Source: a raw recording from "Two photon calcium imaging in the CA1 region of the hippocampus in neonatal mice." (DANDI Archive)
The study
The authors image hippocampal CA1 with a two-photon microscope in unanaesthetised, head-fixed mouse pups 5 to 12 days old, mostly while recording spontaneous movements. They ask how the activity of pyramidal cells and inhibitory interneurons relates to the pup's own movements, and whether that changes with age.

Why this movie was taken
It is one of many recordings of spontaneous activity, not chosen for what it shows, and may be uneventful. Wild-type pup, postnatal day 9; CA1 pyramidal cell layer. One grey panel: GCaMP6s, expressed from a virus injected at birth in both pyramidal cells and interneurons, which this movie has no marker to tell apart; brightening reports calcium rises. The clip runs 0 to 59.48 s in 170 frames, about 0.35 s apart, each the average of 3 raw frames (about 8.5 Hz), so faster changes are blurred. Pixels are nominally 1 µm; the view is about 370 µm wide. No stimulus was given; long movements were recorded at 7.9-39.9 s. The authors corrected motion, but body movements can still shift the focal plane. Edges are trimmed, smoothing is slight, contrast is fixed and bleaching is uncorrected. The picture may be rotated or mirrored.

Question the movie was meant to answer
When and where do cells in this field change in brightness, and how does that relate in time to the recorded movements?

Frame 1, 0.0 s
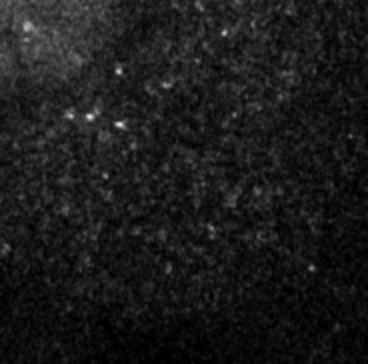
The CA1 pyramidal layer in this nine-day-old pup is mostly quiet: most cell bodies are barely distinguishable from a dim, grainy background, as expected when cytosolic calcium is low and GCaMP6s is weakly fluorescent. The layer holds densely packed pyramidal somata with scattered interneurons, and either type could be among the cells seen here. When a neuron fires, calcium enters through voltage-gated channels and GCaMP6s brightens, then decays over roughly a second or more, so a burst outlasts its spikes.

In newborn rats, early sharp waves accompany twitches and startles, and skin stimulation alone can evoke them, which supports sensory feedback as one drive to CA1 (PMC10217913). Growing perisomatic inhibition is thought to loosen that link, yet in mice CA1 still spends most time in network bursts at P10-12 (PMC9762703). The recording tests where this pup lies in that transition, with long movements between 7.9 and 39.9 s.

A few compact spots, about 10 µm or less across, already stand out, several of them loosely grouped. They may be recently active somata, stably bright cells with high expression, or processes; one frame cannot decide. The diffuse glow in one corner is probably neuropil or out-of-focus tissue, suggesting that the plane cuts the curved layer obliquely. No coordinated population event is evident in this frame.

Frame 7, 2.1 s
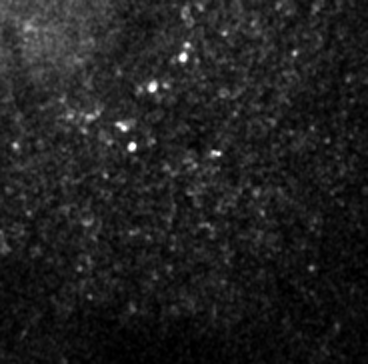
A loose group of CA1 neurons becomes active in quick succession, well before the first long movement at 7.9 s, and a wider recruitment starts with it. One compact soma goes from near background to very bright between 1.1 and 1.4 s, a neighbour about 60 µm away follows at 1.8 s, and a third, with a separate small doublet, by 2.1 s. Such steep rises that then hold suggest short spike bursts loading the cytosol with calcium, which GCaMP6s reports for longer than the firing lasts.

Many fainter cells also appear from 1.4 s, some as rings, as expected when the indicator is excluded from the nucleus. About five cell-sized spots are clearly raised at 0 s and nearly forty at 2.1 s, scattered across the layer. The abrupt onsets, with established spots staying in place, favour firing over a focal shift, though a slight shift could add to the faint cells. Shared input is probable; an unlisted twitch could be the trigger.

One isolated spot present at the start fades over two seconds, so it was probably a decaying transient; a distant one flares at 0.4 s and subsides.

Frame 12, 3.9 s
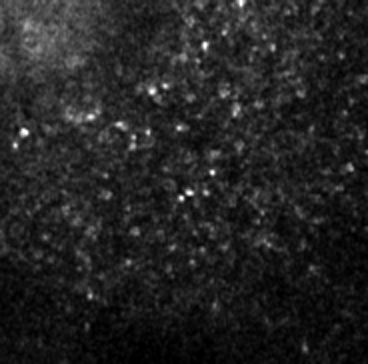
CA1 is being recruited widely: the first group hands over while new cells light across the whole layer, nearly 4 s before the listed movement. Raised cells climb from about forty at 2.1 s to over sixty at 3.9 s, and the diffuse background brightens with them, as when many neurons and their processes load with calcium together. The three bright somata dim meanwhile, the last holding until 2.8 s and down to about a third by 3.9 s, which suits calcium clearance and slow GCaMP6s decay. Beside one of them, about 6 µm off its peak, a spot lights at 3.9 s, so this is probably an adjoining cell.

Onsets are abrupt, within one 0.35 s step, and bunch at 2.8 s and again at 3.9 s, when about twenty cells start together. Each bright cell then decays on its own over a second or so while established spots stay put, which argues for firing over a focal shift, though some faint cells could be focal.

The order follows no clear wavefront. With no long movement listed before 7.9 s, shared network drive is probable, but brief twitches remain possible.

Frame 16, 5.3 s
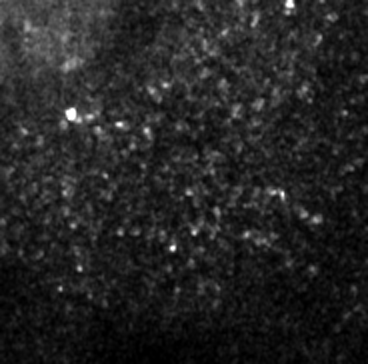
The broad CA1 rise reaches its peak at 4.2 to 4.9 s, about 3 s before the listed movement, and inside it one neuron produces the strongest transient so far. Some seventy-five cells across the layer are raised at once, against about five at the start, and the background has brightened by over a third. This is a partial network event: many cells overlap, though their bursts stay staggered.

A soma roughly 12 µm across goes from near background at 4.6 s to very bright at 4.9 s and holds at 5.3 s, while cells beside it barely change. That contrast favours a burst in this cell over a focal shift. It is probably several closely spaced spikes, but size and brightness do not settle whether it is a pyramidal cell or an interneuron.

Two other cells, about 170 and 250 µm away, light only at 5.3 s. At least four had lit abruptly at 4.2 s and have since dimmed. A patch inside the diffuse glow also brightens by 4.6 s, so this region probably contains active cells as well as neuropil. Shared input is probable; no listed movement explains it.

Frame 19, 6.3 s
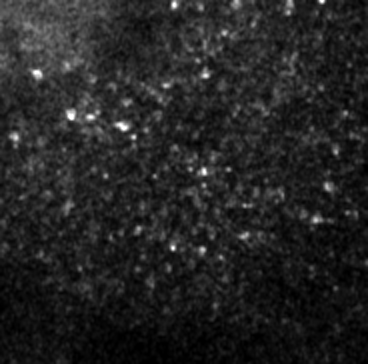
The strongest cell now stops firing or slows, and a second pulse of onsets prolongs CA1's broad rise. Its soma stays near the top of the display range through 5.6 s, which could hide an earlier decline, then shrinks and dims at 6.0 and 6.3 s. It is still well above background, as expected while calcium is cleared and GCaMP6s slowly lets go of it. Of the two distant cells that lit at 5.3 s, one dims while the other stays bright.

About 50 µm from the fading soma, a spot immediately beside an already visible cell lights at 6.0 s. By 6.3 s, several widely separated cells have also risen, one abruptly beside the diffuse glow and others in the middle and on both sides of the field.

About fifteen cells start in each of these two 0.35 s steps, more than the pace before and after, so shared input is probable. Raised cells number near sixty, below the seventy-five around 4.5 s, so the network event is past its peak but not over. Faint cells fading elsewhere leave room for a small focal change. The first listed movement is still about 1.6 s away.

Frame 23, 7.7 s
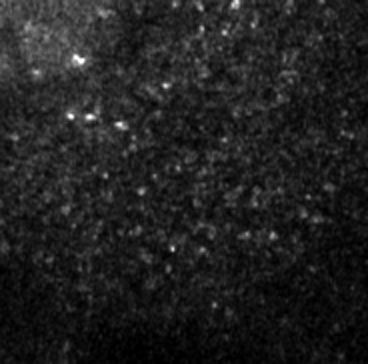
CA1's broad rise is subsiding as the first listed movement approaches, while one new cell fires strongly. Between 6.7 and 7.0 s, a two-lobed cell at the edge of the diffuse glow becomes one of the brightest in the field, and it stays bright through 7.7 s. It is probably a soma with the base of a process filling with calcium, though two touching cells are possible. Its neighbours do not brighten with it, so a focal shift is unlikely.

The earlier strongest soma, about 55 µm away, keeps dimming, losing half its brightness in a little over 2 s. Most cells that rose together by 6.3 s are fading by 7.0–7.4 s, so the shared drive was not sustained. In the adjoining pair, one part fades while the other persists, which favours two separate cells. Onsets fall to a handful per frame from 6.7 s.

No fresh population rise occurs in this last second. Raised cells have fallen from about sixty at 6.3 s to thirty-five at 7.7 s, so the network event came before the movement, due about 0.2 s later, and is decaying into it.

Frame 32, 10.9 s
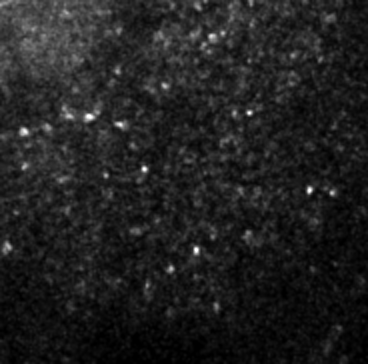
CA1 activity keeps falling as the first listed movement starts at 7.9 s, with no population-wide response. Raised cells drop from about thirty-five at 7.7 s to about twenty-five at 9.2 s, the tail of the earlier rise. A soma about 40 µm from the two-lobed cell brightens by 8.1 s, becomes the brightest in the field at 8.4 s, stays strong through 9.2 s and has mostly decayed by 10.6 s. Its onset straddles the start of movement, so sensory feedback could have driven it, but it is also the spot that was fading at the start of the clip, so it fires without listed movement too. A few small cells also flare at 8.4 s.

About 250 µm away, a faint cell flares at 8.8 s, peaks at 9.2 s and fades. Others follow separately to 10.6 s. By 10.9 s a widely spaced set has come up, some 3 s into movement.

Both lobes of the earlier cell fade together, favouring a single neuron. Two persistently bright cells dim at 8.8 s and recover by 9.2 s, probably a brief focal displacement, since streaked frames begin at 8.4 s.

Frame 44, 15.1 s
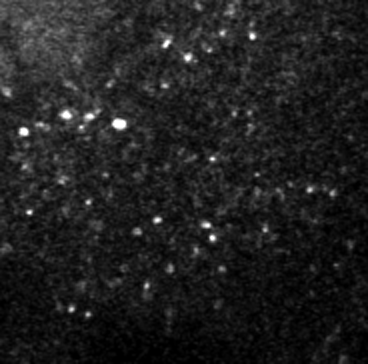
As the listed movement period continues, CA1 shifts from brief transients to a set of cells across the field that come up between about 10 and 13 s and stay lit. About eighteen members are raised by 12.7 s and more by 15.1 s; none was before movement. A large soma near the diffuse glow climbs in steps from 11.3 to 15.1 s, ending very bright, which suggests repeated spiking that adds calcium faster than the cell clears it; a neighbour 30 µm away changes little.

A cell about 55 µm from that soma, patchy until 13.0 s, is bright by 13.7 s. By then two adjoining cells some 140 µm away have lit, one already at 13.0 s, with another about 50 µm from them.

Movement-related drive could sustain this set. A thin process also comes into view at the field's edge over the same seconds, and fine background texture changes, so a slow focal displacement by the moving pup probably contributes. Small steady spots hold their brightness, which argues against a large one.

Other cells still flare briefly: one is bright at 11.6 s and half as bright by 12.3 s.

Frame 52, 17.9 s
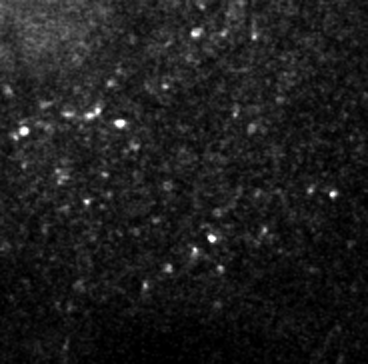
The sustained set dips but does not end, and a few cells rebrighten, still within the listed movement. The large soma near the diffuse glow is at its brightest to about 15.8 s, then shrinks and dims slowly, yet remains bright at 17.9 s. That is long for the decay after a brief burst, so spiking probably tapers rather than stops, although saturation obscures the peak. The cell about 55 µm away fades from 16.2 s. Of the two adjoining cells that lit together by 13.7 s, one is weak by 16.5 s and the other stays bright, so they fire at least partly independently.

A cell 20 µm from this pair, bright earlier in the movement, brightens again by 16.2 s, and a spot touching a persistently bright cell does so at 15.8 s. By 17.6 s a cell some 120 µm from the large soma has newly risen and a far-side cell has brightened again.

About twenty members of the set remain raised together at 17.6 s. Individual members rise while others fall, which argues for firing, but a shared focal displacement could still hold the whole set in view. Few cells outside it join.

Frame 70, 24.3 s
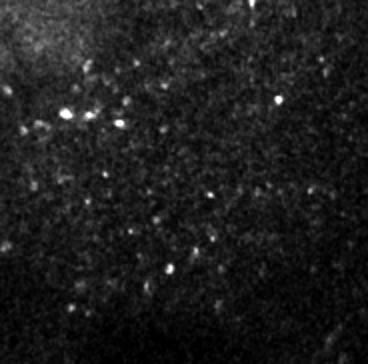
CA1's sustained set stays up 11 to 16 s into movement, with a small burst on top of it. Between 17.9 and 19.7 s raised cells go from about forty to over sixty across the field, eight to ten starting per step, three of them very strong. Most recover by 21.1 s, one staying strong through 20.8 s. Shared input is plausible; faint structures appearing at 19.0 s, and an edge process sharpening with them, leave room for focal change.

The large soma near the diffuse glow is still bright at 24.3 s, so repeated firing or high baseline fluorescence is more likely than slow decay alone. Its companion 55 µm away, which faded from 16.2 s, climbs again to become very bright, probably through renewed spiking. The persistently bright cell holds while the spot touching it fades by 21.1 s, favouring separate sources. An isolated neuron that flared at 18.3 s flares again by 24.3 s, and another lower in the field dips at 21–23 s and rebrightens, so some neurons fire repeatedly within one movement period.

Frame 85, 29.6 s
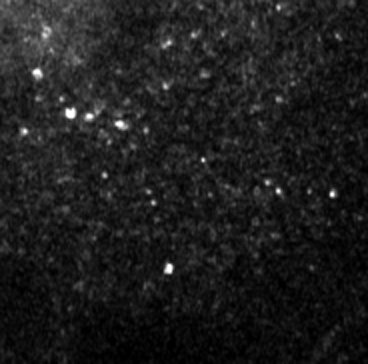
CA1 produces another small burst 17 s into movement, and then its sustained set fades while movement continues. About fifteen cells start at 24.6 s, several from near background, and raised cells reach about sixty, much as at 19.7 s. A cell about 45 µm from the glow-side companion climbs again to very bright by 25.7 s, holds to 27.5 s and then decays over about 3 s, suggesting a spike train that slowed. Lower in the field, the rebrightened neuron stays strong throughout, while the isolated one fades after 27.5 s.

From about 27 s most members of the set that came up early in movement dim together, about twenty at 25.3 s and five by 28.9 s. The edge process fades too, so part of this loss is probably focal return rather than silence.

The companion also dims until 28.9 s, then a very bright centre appears by 29.6 s about 5 µm to its side, where the strongest cell before movement lay, so this is probably that adjoining neuron firing. The original large soma, 50 µm away, only dims slowly. Another soma about 50 µm off flares in the same step.

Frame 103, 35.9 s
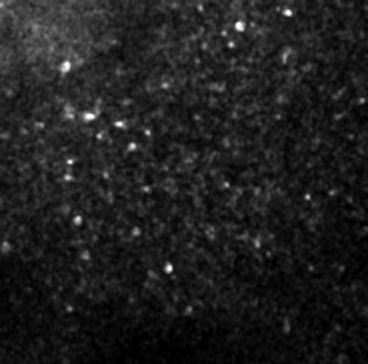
CA1 firing thins out and then recruits a scattered set of neurons, still within the listed movement. The soma that flared at 29.6 s fades by 31.7 s, and by 32.7 s only about fifteen cells remain raised, so ongoing movement does not keep the layer engaged. One neuron on the far side lights at 32.0 s, peaks by 32.7 s and has largely faded by 34.8 s, as after a short burst. The lower neuron dips at 32.7 s and rebrightens by 33.8 s, suggesting renewed firing, though a focal change could contribute.

The neuron that became very bright at 29.6 s stays so until about 32.7 s, then falls within about 2 s to a dim, two-part remnant, as expected where two cells adjoin and both have stopped firing. The large soma 50 µm from it dims only slowly.

Between 34.8 and 35.9 s, several cells up to about 300 µm apart brighten, including one at the edge of the diffuse glow, and raised cells return to about forty. Shared input is plausible 27–28 s into movement. Persistent neighbours hold steady, but small structures appearing widely leave a focal contribution possible.

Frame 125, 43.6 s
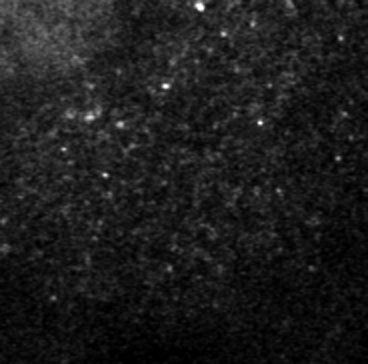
CA1 falls almost silent in the last seconds of the listed movement, and sparse firing resumes once it ends at 39.9 s. A last group of onsets runs to 36.6 s; then almost no cell starts until 40.1 s, and raised cells go from about forty to a handful, as when bursts stop and calcium is cleared. Persistently bright somata hold at 37.3 s and dim only modestly by 39.8 s, so most of the quiet is real. Because it starts about 3 s before movement ends, it is not clearly the after-movement drop described in other work.

Several cells light at 40.1–40.8 s, just after the listed end. The two-lobed cell at the glow's edge that fired before movement is among them, both lobes together, and one neuron about 60 µm from the nearest persistent soma steps up at 40.5–41.2 s and stays bright, probably through continued spiking. Sensory feedback, a release from suppression or chance could explain them. Streaking between scan lines peaks at 39–42 s, so small body motion may outlast the listed movement.

The two-lobed cell fades by 43.6 s; two further cells, about 130 µm apart, flare then. No population rebound has occurred by 43.6 s.

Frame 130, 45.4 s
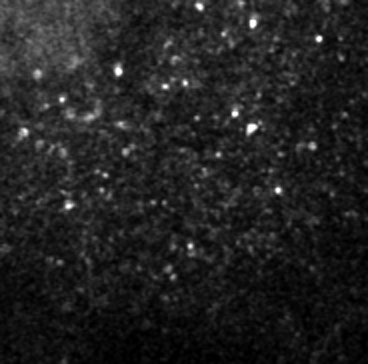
CA1 now recruits a widening set of neurons 4 to 5.5 s after the listed movement ended, with the sharpest near-coincident start so far. One soma near the diffuse glow goes from near background to very bright at 44.0 s; it is the same cell that lit at movement onset, so it also fires at rest. Another about 145 µm away follows at 44.3 s. Several weaker cells appear by 44.7 s and more by 45.0 s, and at 45.4 s about twenty-five start within one 0.35 s step. By then newly active cells span some 300 µm and about sixty are raised, against fifteen at 43.6 s. They include a large soma that builds over about 0.7 s. The first two stay bright, so slow GCaMP6s decay makes staggered bursts overlap.

The persistent group near the glow changes little and a small spot beside the large soma fades, which favours firing over a field-wide focal shift, though some faint cells could still be focal. Shared network input is probable and an unlisted twitch possible; no clear wavefront shows.

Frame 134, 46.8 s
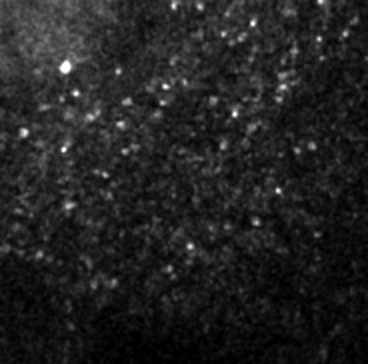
CA1's broad rise after movement is sustained by replacement: its leading cells decay while new ones fire, 6 to 7 s after the listed movement ended. Raised cells stay near sixty from 45.4 to 46.5 s with many onsets in each step, so this is a partial network event at its height rather than a single synchronous burst. The large soma that peaked at 45.4 s falls to half by 46.5 s and a third by 46.8 s, and the two cells that lit at 44.0 and 44.3 s also weaken, as expected once spiking slows and calcium is cleared.

The strongest new event is a roughly 12 µm soma at the glow's edge, inconspicuous at 46.1 s, very bright at 46.5 s and still so at 46.8 s. The abrupt step suggests a spike burst, about 50 µm from the fading 44.0 s cell. Another cell flares at 45.8 s and fades by 46.5 s, and one nearer the glow appears at 46.1 s and strengthens as its neighbour 15 µm away dims.

Several central bright cells stay in place, favouring firing, but a far-side group of faint structures at 46.8 s could be partly focal. Continuing network drive is probable; an unlisted twitch remains possible.

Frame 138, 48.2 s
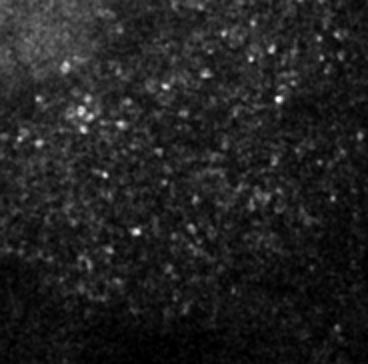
CA1's broad rise continues at a plateau 7 to 8 s after the listed movement ended, now with several neighbouring neurons active together. About 45 µm from the glow-edge soma, a tight group strengthens from 47.5 s. One member becomes clearly bright by 47.9 s with a dark centre, as expected for a soma whose nucleus excludes GCaMP6s, and another lights beside it at 48.2 s.

Also at 47.5 s, a weak far-side cell about 200 µm away brightens abruptly and stays bright, a small cell some 50 µm from it appears, and an isolated soma about 135 µm from the group begins a rise that peaks at 47.9 s. Ten to sixteen cells start in each step, enough to replace those that fade, so about fifty remain raised. Shared input is probable, perhaps local within the group, although several faint structures change at 47.5 s, so some focal contribution is possible.

The glow-edge soma decays over about a second as calcium clears, and much of the far-side faint group has gone. Nearby persistent cells hold.

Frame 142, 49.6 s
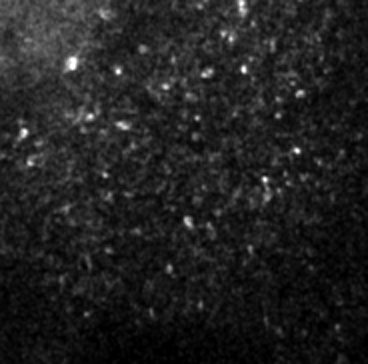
CA1's local group winds down, and activity passes to a more widespread set of neurons about 9 s after the listed movement ended, keeping the broad rise going. Most of the tight group dims by 49.3 s while one member stays bright, and the isolated soma fades from 48.2 s, half gone by 48.9 s as a neighbour about 50 µm away lights and holds.

By 49.3 s at least five cells spread over some 260 µm have brightened, too close in time to order at this frame rate. The strongest lies at the glow's edge: it appears as a ring around a dark nucleus, then becomes uniformly very bright by 49.6 s, as calcium builds during a burst. It sits about 7 µm from the soma that faded by 48.9 s, so it is probably an adjoining cell rather than a second burst. Two more far-side cells strengthen by 49.6 s.

Shared network input is probable. Several persistent cells hold, although blurring of the group at 48.9 s suggests some focal change. Over fifty cells are still raised at 49.3 s, close to the number at the peak some 3 s earlier.

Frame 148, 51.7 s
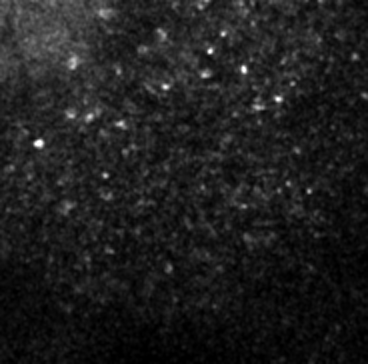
CA1's widespread rise fades while individual neurons restart at different times, 10 to 12 s after the listed movement ended. Raised cells halve from about fifty-five at 49.3 s to under thirty at 51.4 s. Far-side cells and a lower soma lose most of their signal by 50.7 s, consistent with reduced firing and calcium clearance. The glow-edge soma stays very bright to about 50.3 s, dips at 50.7 s and brightens again at 51.0 s before fading, so it probably fires a second burst.

At 50.7 s an elongated cell appears, and a compact one about 75 µm away emerges and strengthens by 51.0 s; the first fades by 51.7 s while the second holds better. Another cell, 20 µm from the elongated one, lights abruptly at 51.7 s. About 240 µm away, a previously weak soma brightens at 51.4 s and becomes the strongest in the field by 51.7 s.

These separate onsets look like single-cell firing as the network event ends. One persistent cell dims at 50.7 s and recovers at 51.0 s while nearby bright cells hold, favouring a local cause, though a small focal change remains possible.

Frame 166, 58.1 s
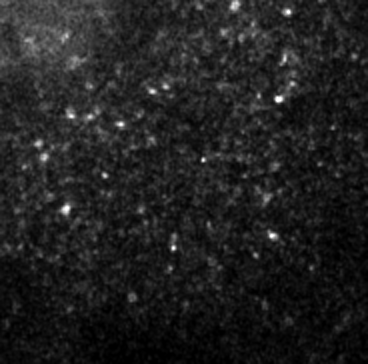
CA1 falls into its quietest stretch since the movement ended, then recruits a wide set of neurons together about 18 s after it. The strong soma of 51.7 s and most other active cells fade by 53.8 s, and from 53.5 to 55.6 s only about five to eight cells are raised and almost none starts. One compact neuron flares at 52.4–52.8 s and is nearly gone by 54.9 s, as after a short burst. Several persistent cells hold through 56.0 s, so the lull probably reflects reduced firing more than loss of focus.

A soma on the far side lights at 56.7–57.0 s. From 57.4 s ten to fifteen cells start per 0.35 s step, and by 58.1 s over forty are raised across some 300 µm. One of them, bright at 51.7 s and weak at 57.0 s, fires again; the earlier strong soma also partly recovers, with a neighbour about 15 µm away. This is a new network event in the making: shared input is probable and an unlisted twitch possible. Faint structures appearing widely suggest some focal contribution.

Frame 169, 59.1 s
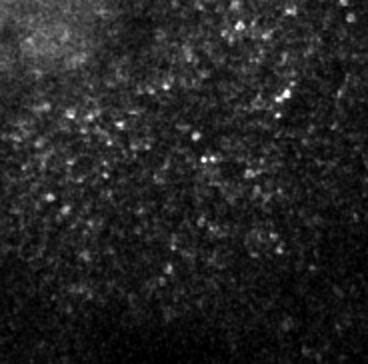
CA1's new network event keeps building about 19 s after the listed movement ended, because new neurons join faster than the first ones fade. Thirteen to nineteen cells start in each step, and about seventy-five are raised at 59.1 s, as many as in the broad rise before movement. At 58.4 s a soma lights abruptly about 20 µm from the bright soma that had lit at 57.7 s, which itself dims by 59.1 s. By 58.8 s a small cell and, some 90 µm away, a round soma have appeared; the soma strengthens by 59.1 s, as calcium builds during firing. A cell touching another bright one also flares at 59.1 s.

Shared network input is probable, but some of this turnover may be focal: a small spot dips at 58.4 s and recovers, a thin process shows only at 58.8 s, and faint rings appear widely by 59.1 s.

Across the clip, field-wide rises come both before and after the long movement, with smaller bursts and a sustained set of cells during it. None is clearly locked to its start or end, though one recording cannot exclude weak coupling.

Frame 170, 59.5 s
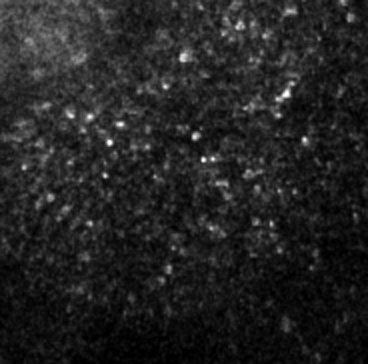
CA1 ends the clip with a broad rise still at full strength, about 19.6 s after the listed movement ended. Close to eighty cells are raised, as many as at the peak before movement, and about ten start in this last 0.35 s step. Among them, a soma roughly 10 µm across goes from a faint patch to very bright, and a compact cell about 150 µm away rises from near background. A few weaker cells strengthen too. Two neurons that lit about a second earlier dim meanwhile, while the cell that flared at 59.1 s nearly holds.

The round soma and the close pair of bright spots between the two new cells stay in place with little change in brightness, so firing explains these onsets better than a field-wide focal shift. Small faint structures that change shape could still be focal or noise. With so many cells rising within 2 s, shared input is more likely than chance. Because the clip stops here, neither the event's decay nor any movement that may follow can be seen.

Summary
CA1 in this nine-day-old pup alternates between quiet and broad, partial network events, each built from short single-cell bursts that GCaMP6s reports as an abrupt rise and a decay of about a second. The first event starts at 1.4 s, peaks at 4.2–4.9 s with about seventy-five cells raised against five at the start, and is subsiding when movement begins at 7.9 s. During the listed movement (7.9–39.9 s) activity is moderate and less synchronous, with small bursts near 19, 24.6 and 36 s. A set of twenty to thirty cell-sized spots across the field comes up at 10–13 s and stays lit until about 27 s; an edge process appears with them, so focal displacement probably contributes. The layer goes almost silent at 37–39.8 s. Broad events return at 44–50 s and from 57 s to the end, separated by a lull at 53–56 s. Onsets show no wavefront. Shared network input is probable; many cells stay dim even at the peaks.

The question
The movie answers this partly. Cells change brightness throughout the clip and across most of the layer. All onset groupings beyond what shuffled timing would give fall outside the listed movement, at 1.4–7, 44.7–48.6 and 57.4–59.5 s. The first event precedes movement by several seconds and decays through its start, so this movement did not cause it. One strong cell lights at 8.1 s, compatible with sensory feedback, but it also fires at rest at 44.0 s. The near-silence begins 3 s before movement ends, and the next event follows its end by 4 s, so neither is clearly locked to it. Another clip of this pup also shows a rise starting about 2 s before a listed movement, peaking just after its start, and others without one. Unlisted twitches, focal shifts and a single long movement prevent a firm test.

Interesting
1. The broad events last 5 s or more and pass between neurons, with quiet between. In mice, CA1 network bursts take up most time at P10-12 (PMC9762703), and early sharp waves can arise without movement (PMC10217913), so internal network bursts are a fair guess. That the events are synchronous is fairly sure; their origin is not. Field and muscle recordings together would separate them from twitches.

2. The set lit at 10–27 s could be movement-driven cells, perhaps interneurons, or cells brought into focus by the moving pup. Confidence in either is low: small steady spots hold, but fine texture and a process change too. Imaging several planes with a calcium-independent interneuron marker would decide.

3. Bright cells near the glow are closely packed, and successive bursts can come from neighbours: the cell at 24.3 s and the one at 29.6 s lie about 5 µm apart, and the glow-edge cells of 46.5 and 49.3 s about 7 µm. This could reflect shared input or chance. Confidence is low because signals overlap; faster imaging with shuffled event times would test it.

